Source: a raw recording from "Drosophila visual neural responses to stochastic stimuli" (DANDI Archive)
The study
The authors alter ion channel expression in single cell types of the fly motion-detection circuit and ask how the timing of excitatory and inhibitory inputs sets the speed tuning of motion detection. Mi1 is an excitatory medulla input to the direction-selective T4 cells.

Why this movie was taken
It is one of many recordings of visual responses in control and manipulated flies (other Mi1 files: NaChBac, slowpoke, no manipulation). It was not chosen for what it shows and may be uneventful. A living female Drosophila expresses a dominant-negative eag potassium channel in Mi1; Mi1 neurons in the optic lobe are imaged by two-photon microscopy (930 nm) with GCaMP6f, which brightens as calcium rises. One greyscale fluorescence panel; no structures labelled. The session used visual stimuli, but what was shown during this clip, and when, is not stored. Horizontal stripes or uniform flicker are probably stray stimulus light. Excerpt of raw frames 4741-5520 of 10105, 4 averaged per frame: 195 frames, 0 to 59.69 s, assuming 13 Hz (the series header says 3 Hz, taken as an error). Apparently already motion-corrected, so jumps or black margins may be artefacts; no bleaching correction. Fixed contrast, 1 px smoothing; scale not recorded; orientation may be rotated or mirrored.

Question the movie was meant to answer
Does Mi1 calcium fluorescence change over time during the session, and if so where and with what time course?

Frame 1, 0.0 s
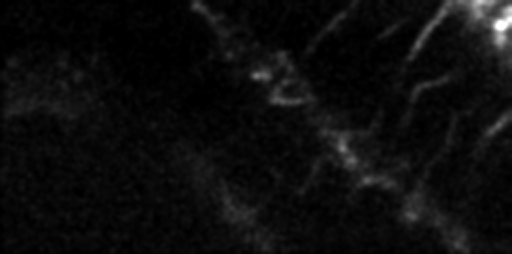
Mi1 neurons repeat once per column across the fly medulla, so each samples one point of visual space. In other work, light lowers glutamate release from the lamina cell L1, relieving inhibition of Mi1; Mi1 then depolarises, calcium enters, and its terminals excite T4 dendrites with acetylcholine. Mi1 normally arborises in layers M1, M5 and M9-10. Here these cells carry a dominant-negative eag subunit, which should weaken a voltage-gated potassium current that helps repolarise the membrane and could therefore change how large or long their responses are. GCaMP6f reports the calcium consequence, not voltage itself.

The arbors form a patchy oblique band across the neuropil, with thin neurites running between it and a much brighter cluster at one edge, and a fainter, parallel band on the other side. This probably reflects successive Mi1 layers, with M5 in the middle, but the brightest cluster could be M1 arbors or cell bodies, and the diffuse patch farther off may be out-of-focus tissue or background. Uneven brightness can come from indicator amount, membrane density and focal depth as well as calcium. One frame therefore gives a baseline, not an activity state: whether any arbor is responding depends on how it changes next.

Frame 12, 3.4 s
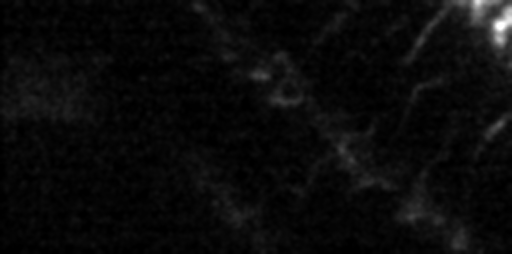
The Mi1 arbors lose GCaMP6f signal together, probably because calcium is falling across many columns at once. The middle band, the fainter parallel band and the neurites joining the layers dip at 1.5-1.8 s but are fully back at 2.2 s, so that dip was only a fluctuation. The real fall starts at 2.5 s, when the middle band loses about a quarter of its signal within one frame, and by 3.4 s it has lost more than a third. No single column stands out, as expected if the cells share a change in input. Faint horizontal stripes, probably stimulus light, appear from 2.2 s, just before the fall, so the change in input was probably visual.

Calcium extrusion and buffering would lower the signal once Mi1 depolarisation closes fewer calcium channels. The quick first step fits a response ending, with slower clearance after it, but it cannot be assigned to the eag manipulation. A small focus shift is a real alternative: some neurites fade in and out and one loop changes outline. The brightest core barely changes, but it is clipped by the display. The diffuse patch does not follow the arbors, which favours background over Mi1 calcium there.

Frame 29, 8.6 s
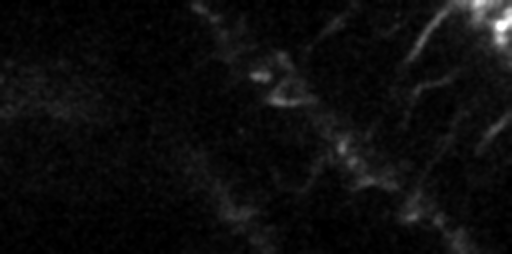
The Mi1 arbors regain GCaMP6f signal after several seconds at a low level, so calcium is probably rising again in many columns together. The middle band stays dim until about 6.5 s, with a brief gain at 6.8 s that is lost again at 7.1 s. From 7.4 s its compact swellings, the loop and the neurites leading toward the bright cluster all step up, and they stay brighter through 8.6 s. The parallel band is fainter throughout, but in proportion it rises at least as much, by about two thirds.

Because the signal recovers, bleaching cannot explain the earlier loss. A shared rise fits renewed depolarisation opening voltage-gated calcium channels, perhaps as L1 inhibition lifts. The faint stripes last through the dim period and are gone by 7.4 s, as the arbors brighten, so a visual cause is likelier than a spontaneous one, although the stimulus is not recorded. Weakened eag current could prolong such depolarisation, though nothing here tests that. Focus remains a competing explanation: the swellings look sharper as they brighten, and the loop and fine branches keep changing outline. The diffuse patch does not brighten with the arbors, which again argues that it is background.

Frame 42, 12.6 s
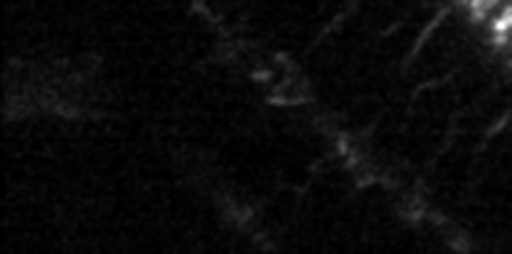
Mi1 calcium probably stays high across the imaged columns for a few seconds and then falls in all of them together. The middle band holds its raised GCaMP6f signal from 8.6 to 11.7 s, its compact swellings fluctuating from frame to frame. It then drops by about a third between 12.0 and 12.6 s, as do the parallel band and the neurites joining the layers. The high phase has lasted about five seconds.

Continued calcium entry balanced by extrusion would explain the plateau, and the fall would follow if Mi1 repolarises, perhaps as L1 inhibition returns. Most of the drop takes about 0.6 s, so calcium clearance plus indicator decay could account for it. The faint stripes, absent while calcium was high, return at about 12.0 s, just before the steepest loss. A second high-to-low swing that starts with the stripes points to stimulus light and makes drift or bleaching unlikely, but does not show an eag effect.

The diffuse patch brightens a little from 10.5 to 12.0 s and then only returns to its usual level, arguing against a general loss of excitation light. Focus still matters: by 12.6 s the loop's upper limbs have faded more than its base.

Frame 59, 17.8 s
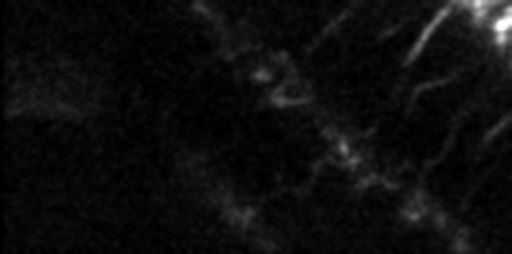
Mi1 calcium probably stays low for nearly five seconds and then rises again across the imaged columns. From 12.6 to 17.2 s the middle band remains dim, with only small fluctuations. By 17.8 s the band, the parallel band and several neurites toward the bright cluster have all gained GCaMP6f signal, most of it within 0.6 s.

The largest gain is in the thick straight neurite, whose signal more than doubles while the middle band gains about 70%, as expected if depolarisation reaches the shafts linking the layers and opens calcium channels there as well as in the arbors. But thin processes are also the most sensitive to focus: the curved neurite nearly vanishes at 14.5 and 16.9 s yet shows at 16.0 s. A shared rise in separate layers, with little in the diffuse patch, favours calcium, though movement may exaggerate it in the neurites.

The faint stripes accompany this whole low phase and are gone by about 17.2 s, just before the arbors brighten. This second rise comes roughly 10 s after the first. An alternating stimulus could do this; two cycles with the stripes marking both low phases make it more likely than chance, but reveal no eag effect.

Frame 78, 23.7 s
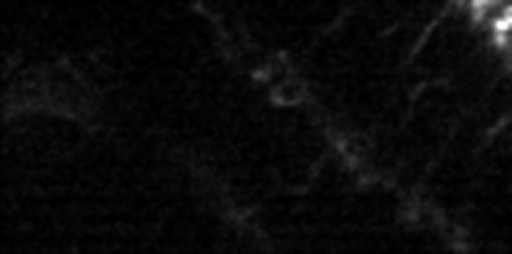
Mi1 calcium probably stays high across the imaged columns for about five seconds, then falls together again. The middle band, the parallel band and the neurites hold most of their GCaMP6f signal from 17.8 to 21.8 s. They start to dim at about 22.5 s, and the thicker straight neurite and middle band are weaker still at 23.7 s. Sustained calcium entry followed by repolarisation and clearance would explain this.

The fall comes about 10 s after the previous one, matching the spacing of the two rises, which strengthens the case for a repeating visual drive. Faint horizontal stripes, absent during the high phase, reappear at 22.2 s, just ahead of the fall, as they did before the earlier falls. They are probably stray stimulus light, so the stimulus probably changed first and calcium followed, but its pattern and contrast remain unknown.

Focus looks less sufficient as the sole cause: the loop's outline is fuller at 23.7 s than at 21.8 s, although its signal is weaker. The diffuse patch persists through the fall, as expected for background. An eag effect cannot be judged without controls.

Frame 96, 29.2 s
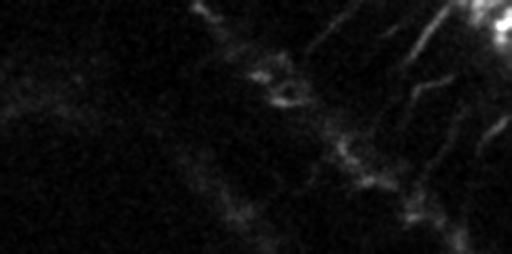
Mi1 calcium probably stays low for about three more seconds and then climbs for a third time across the imaged columns. GCaMP6f signal in the middle band and neurites is weakest at about 26.5 s, starts to gain by 27.1-27.4 s and is strongest at 29.2 s, when both bands have about twice their lowest signal. The graded rise fits calcium entry outpacing extrusion as Mi1 depolarises, with the indicator averaging over time.

This rise comes about 10 s after the last, so a repeating drive is now more likely. The faint stripes persist through the low phase and weaken from about 27 s, as calcium begins to rise, which suggests both follow the stimulus. They need not mean brighter light during the low phase, since display modulation could produce them, so whether this is an ON response stays open.

The curved neurite is very faint at 26.5 s and the swellings sharpen by 29.2 s, so focus probably exaggerates the gain. The diffuse patch shows no matching rise, again unlike the arbors.

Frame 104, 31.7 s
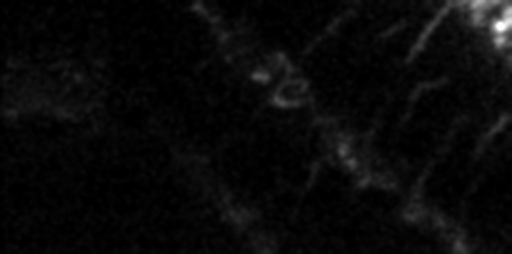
Mi1 calcium probably stays raised across the imaged columns but sags slightly from its peak. The middle band, parallel band and neurites keep most of their GCaMP6f signal, fluctuating through 31.4 s, then look weaker at 31.7 s. A small sag during maintained drive could reflect partial adaptation, or calcium extrusion gaining on entry as depolarisation eases. In a cell with weakened eag current, other potassium channels could still limit the response, but this movie cannot separate these possibilities.

The last dip is not clearly a calcium fall. At 31.7 s the loop closes into a fuller ring while the curved neurite fades, and neighbouring processes changing in opposite directions point to a shift in focal depth. The background light is also at its lowest in this interval at 31.7 s, so a brief change in the stimulus could contribute. The stripes that have marked each low phase are still absent. The earlier falls came about 10 s apart, so a third would be expected near 32.5-33 s; this single-frame weakening is too slight and too early to count as one.

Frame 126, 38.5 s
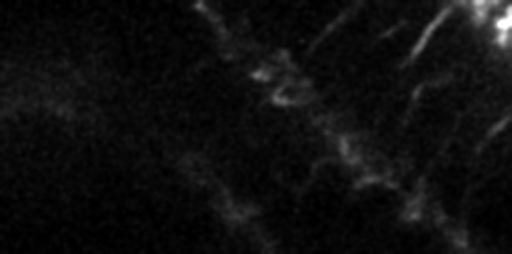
Mi1 calcium probably falls for a third time across the imaged columns, stays low for nearly five seconds, then rises for a fourth. GCaMP6f signal recovers at 32.0-32.3 s, so the dip at 31.7 s was a brief fluctuation and not the start of the fall. The middle band and neurites then drop from 32.6 s, remain weak through 37.2 s and are strong by 38.5 s in both bands and the straight neurites. Fall and rise each come about 10 s after the last, as expected if a repeating visual drive depolarises the cells together and reopens calcium channels.

The faint stripes return at 32.0-32.6 s, around the start of the fall, accompany the low phase again and are hardly visible at 37.2 s, before the arbors brighten. That order fits a stimulus change preceding calcium entry, though its polarity remains unknown.

The curved neurite stays visible through this low phase, so loss of focus explains the dimming less well. The background haze also lifts slightly at 38.5 s, so stray or out-of-focus light may add to the rise.

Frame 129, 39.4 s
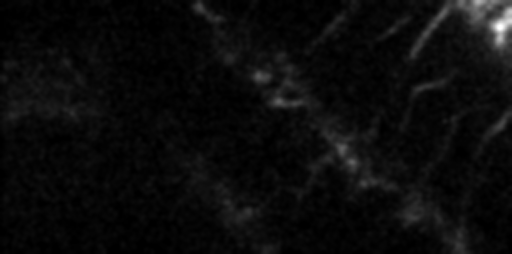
Mi1 calcium probably stays raised, a second or so into the fourth high phase, while the tissue shifts slightly in depth. GCaMP6f signal eases in both bands and the thick straight neurite between 38.5 and 39.4 s, but the curved neurite becomes more continuous and a thin neighbouring process shows a side branch. The loop meanwhile loses its upper limbs and keeps its base. A shared calcium fall should not make thin neurites clearer as the arbors weaken, so a different slice through the same cells is the simpler reading. Brain movement from muscle or breathing could cause this, and in-plane motion correction would not remove it.

A small sag after the rise, from adaptation or calcium extrusion catching up with entry, could be mixed in but cannot be separated here. Earlier high phases lasted about five seconds, and no stripes have returned, so a true fall would be expected later, near 42.5-43 s.

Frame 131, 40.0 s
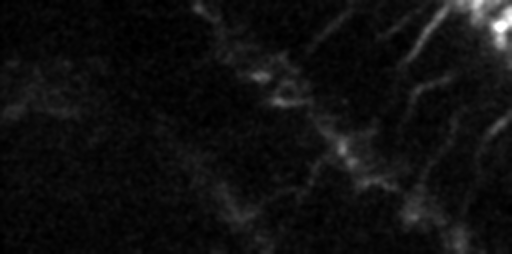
Mi1 calcium probably stays raised, about two seconds into a high phase that earlier lasted around five: both bands and the brightest swellings regain GCaMP6f signal, by more than a quarter since 39.4 s, which undoes the sag seen just before. Continued calcium entry balanced by extrusion would keep the average high, while a varying stimulus or movement produces the ups and downs.

The curved neurite and the thin process beside it look weak at 39.7 s and are clear again by 40.0 s, while the middle band climbs steadily. A drop and recovery within 0.6 s in the shafts alone is better explained by the tissue moving through the focal plane than by repolarisation. The loop also regains its upper limbs and the thin process loses its side branch, so the depth shift noted at 39.4 s has partly reversed. The background haze is raised at 39.7-40.0 s, but the arbors gain more than it does.

This slice also shows a fine process running almost continuously from the middle band to the parallel band. It is probably an Mi1 axon linking M5 to M9-10, which supports reading the bands as successive layers of the same cells.

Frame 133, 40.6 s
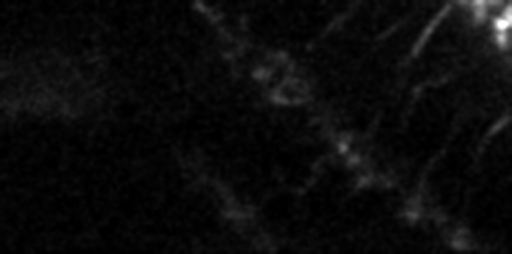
Mi1 calcium probably remains raised and is fluctuating more than falling. GCaMP6f signal drops by about a quarter from 40.0 to 40.6 s in both bands, including the compact swelling beside the loop, and in the curved neurite, but this only returns the arbors to their level at 39.4 s. Partial adaptation, or extrusion gaining on calcium entry, could contribute, and weakened eag current would not prevent it if other potassium channels still act. The background light falls over the same frames, so the stimulus may have changed briefly as well.

Movement in depth again explains much of the change. The loop opens into a fuller ring as the arbors around it weaken, and the neurite below the curved one is a clear straight segment at 40.3 s, then much fainter 0.3 s later. The probable axon toward the parallel band also loses its far stretch. Such uneven changes do not suit a shared repolarisation, the stripes have not returned, and the fall would not be expected until about 42.5-43 s, so this is not yet a fourth fall.

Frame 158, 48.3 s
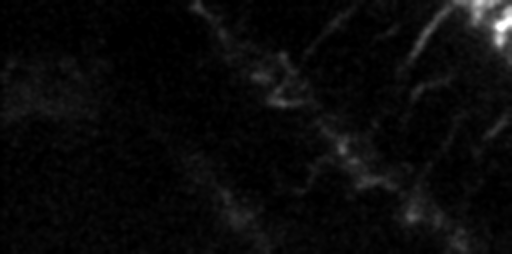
Mi1 calcium probably falls for a fourth time across the imaged columns, stays low for nearly five seconds, then begins a fifth rise. GCaMP6f signal is still high at 42.2 s, so the sag at 40.6 s was not the fall. Both bands and the thick straight neurite are weaker by 43.1 s and remain low through 47.1 s. They start up together at 47.4 s, but by 48.3 s the middle band is only about halfway back and its swellings have not clearly regained their earlier strength.

Falls and rises keep recurring about every 10 s, which makes spontaneous activity a poorer explanation than a repeating visual drive. The stripes return at 42.2 s, just before the fall, mark the low phase and fade by 47.4 s, as the arbors start to brighten. Background light was also steadier in this low phase than in the high phase before it, so the cells may be silent under steady light and active under changing light. Each high phase then need not be one steady depolarisation: brief responses to flicker or motion could merge, because calcium and GCaMP6f decay slowly and frames are averaged.

The curved neurite remains visible through most of the low phase and the diffuse patch persists, so focus alone is unlikely. Any eag effect remains untestable here.

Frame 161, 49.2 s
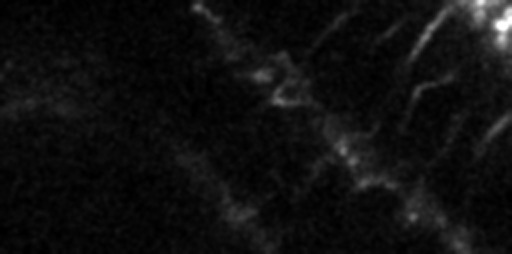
Mi1 calcium probably keeps climbing in the fifth high phase. After a brief dip at 48.6 s, GCaMP6f signal recovers in both bands at 48.9 s. By 49.2 s it is clearly stronger in the middle band's swellings, the curved neurite and the straight neurite nearest it at the tissue's edge. A gain in arbors and shafts together fits calcium entry still outpacing extrusion nearly two seconds after the rise began, as in the graded third rise. The dip is too short to be a repolarisation of its own and is better read as flicker or movement.

The slice also changes. The curved neurite becomes continuous and extends farther toward the middle band, while the probable axon toward the parallel band loses its distinct bend and blurs. Focus therefore probably exaggerates the gain in the thin neurites. The diffuse patch changes shape rather than simply brightening with the arbors, so it may be moving tissue seen out of focus.

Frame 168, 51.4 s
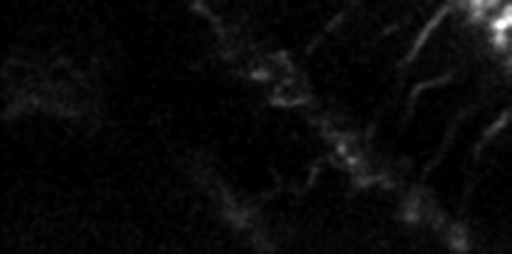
Mi1 calcium probably stays raised through the middle of the fifth high phase, easing a little from its peak. The middle band's swellings and the thick straight neurite are weaker than at 49.2 s but still well defined at 51.4 s. Calcium extrusion gaining on entry, or mild adaptation, could produce such a sag, as in earlier high phases.

The unevenness again suggests movement in depth. The curved neurite weakens by 49.8-50.5 s and partly recovers by 51.1 s, when the arbors do not rise with it. By 51.4 s the probable axon leaving the middle band has regained its sharp bend and reaches nearly to the parallel band, while the far part of that band fades. A repolarisation shared by all columns should not reveal a fine axon as it dims other parts.

No stripes reappear, consistent with the low-phase stimulus not having returned. On the 10 s spacing, the next fall is due near 53 s.

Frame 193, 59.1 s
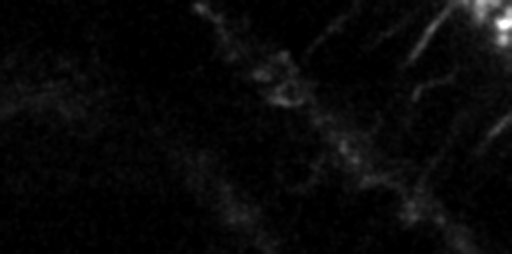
Mi1 calcium probably falls for a fifth time across the imaged columns, then rises for a sixth. GCaMP6f signal holds until 52.3 s and drops by 52.6 s in both bands and the neurites, near the expected time. It is weakest around 55.4 s. A small gain at 56.0-56.3 s, most visible in the thick straight neurite, does not last in the bands, and arbors and shafts then step up together at 57.5-57.8 s. Reduced calcium entry with continued extrusion, then renewed depolarisation, would explain this.

The stripes return at 52.3 s, about when calcium starts to fall, and fade by 57.2 s, just before the arbors recover, so the roughly 10 s cycle again follows the probable stimulus light. Background haze lifts at 57.8 s but is gone at 59.1 s, while the neurites stay bright, so stray light cannot account for the whole rise.

The swellings are weaker at 59.1 s than at 51.4 s, and the probable axon is blurred although the loop is a full ring; a depth shift could cause this, as could adaptation, or the brief dip in background light at 59.1 s if it reflects the stimulus. The movie supports repeated, shared calcium changes, but not their ON or OFF polarity or any eag effect.

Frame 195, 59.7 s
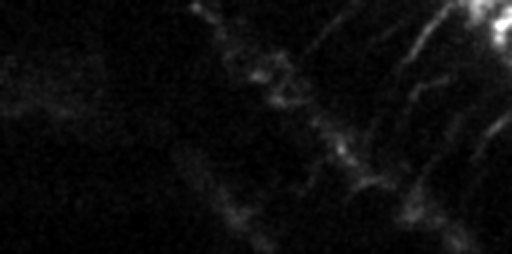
Mi1 calcium probably stays raised about two seconds into the sixth high phase, recovering from a brief dip. Both bands gain GCaMP6f signal in two steps from 59.1 to 59.7 s, by about a quarter in all, and the compact swellings and the curved and thick straight neurites brighten with them. Their weakness at 59.1 s was therefore a short fluctuation more than adaptation. Calcium entry may be outpacing extrusion again, perhaps as the stimulus brightens or changes, since the background light recovers over the same frames. Focal depth adds to it: the loop loses its full ring and does not brighten with the rest.

The slice now catches longer stretches of several neurites. The thick straight one and the one at the tissue's edge extend farther toward the middle band, and a faint continuation appears below the curved one. This supports their being Mi1 shafts running from the bright cluster into the arbors.

The clip ends before the next fall, due near 63 s. It answers the question with shared swings about every 10 s, probably stimulus-driven; testing an eag effect would need the stimulus record and control flies.

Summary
Mi1 neurons carry ON signals from lamina inputs to T4. In other work, light relieves inhibition from L1, Mi1 depolarises and calcium enters (PMC6845231). Here both arbor bands, probably M5 and M9-10, and the neurites joining the layers gained and lost GCaMP6f signal together. Calcium probably fell at about 2.7, 12.4, 22.7, 32.8, 42.5 and 52.6 s, and rose at about 7.2, 17.5, 28.1, 37.8, 48.4 and 57.7 s (half-way times). Each high or low phase lasted about five seconds, with entry probably balancing extrusion in the high phases.

Faint stripes, probably stimulus light, accompanied all six low phases. They appeared a few tenths of a second before or around each fall, and were gone just before or as each rise began. Background light was steady in the low phases but varied about three to four times more from frame to frame in the high ones. A repeating visual drive, perhaps steady light alternating with changing light, is therefore much likelier than spontaneous activity. Depth shifts altered the loop and thin neurites throughout. Low-phase signal fell by only about 5%, so bleaching was small. Nothing here isolates an eag effect.

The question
Answered for where and when; the cause is only inferred. Fluorescence changes in both bands and their neurites with a repeat of 10 s, or roughly 43 s if the 3 Hz header is right. High-phase signal was about 1.5 times the low in the middle band, 1.6 in the parallel band and 2.0 in the thick straight neurite. Most of each fall took about 0.6 s, with a slower tail; rises took about 0.5 to 2 s. The core of the bright cluster is clipped, but its margin followed the cycle by about a fifth; the diffuse patch hardly did. In-plane drift was negligible, but focus drift and missing stimulus times leave true calcium amplitude, polarity and cause open. A clip from an unmanipulated control fly showed no clear 10 s cycle in its cells, and another fly with the eag construct followed its stripes only weakly. Those clips come from other parts of their sessions, so this is no test of the construct.

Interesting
1. Mi1 shafts, not only arbors, followed the cycle, and the thick one gained proportionally most, as at 17.8 s. Depolarisation may open calcium channels along the whole neurite. Confidence is moderate, because thin processes are most sensitive to focus and the arbors include more unresponsive background. Volumetric imaging with a calcium-insensitive red marker would test it, and local channel block could show whether shaft calcium enters there.

2. Calcium was low while the stripes were present and began to recover within about half a second of their loss (17.2-17.8 s, 37.2-38.5 s). In other work, a 5 s light flash gives Mi1 a transient that decays to a plateau within 2 s (PMC6845231). Here the average high phase rose to a plateau without an early peak, which suits repeated drive by changing light better than one light step. The association is strong, its meaning unsure. Recording light with a photodiode while presenting steps, flicker and gratings separately would distinguish these.

3. Within high phases, both bands fluctuated by 7-10% and tended to be brighter in frames with more background light, after that light was subtracted. This could be an ON response to a varying stimulus, but the link is weak and leaked light or movement could mimic it. Confidence is low. Aligning unaveraged frames to the recorded stimulus would test it.

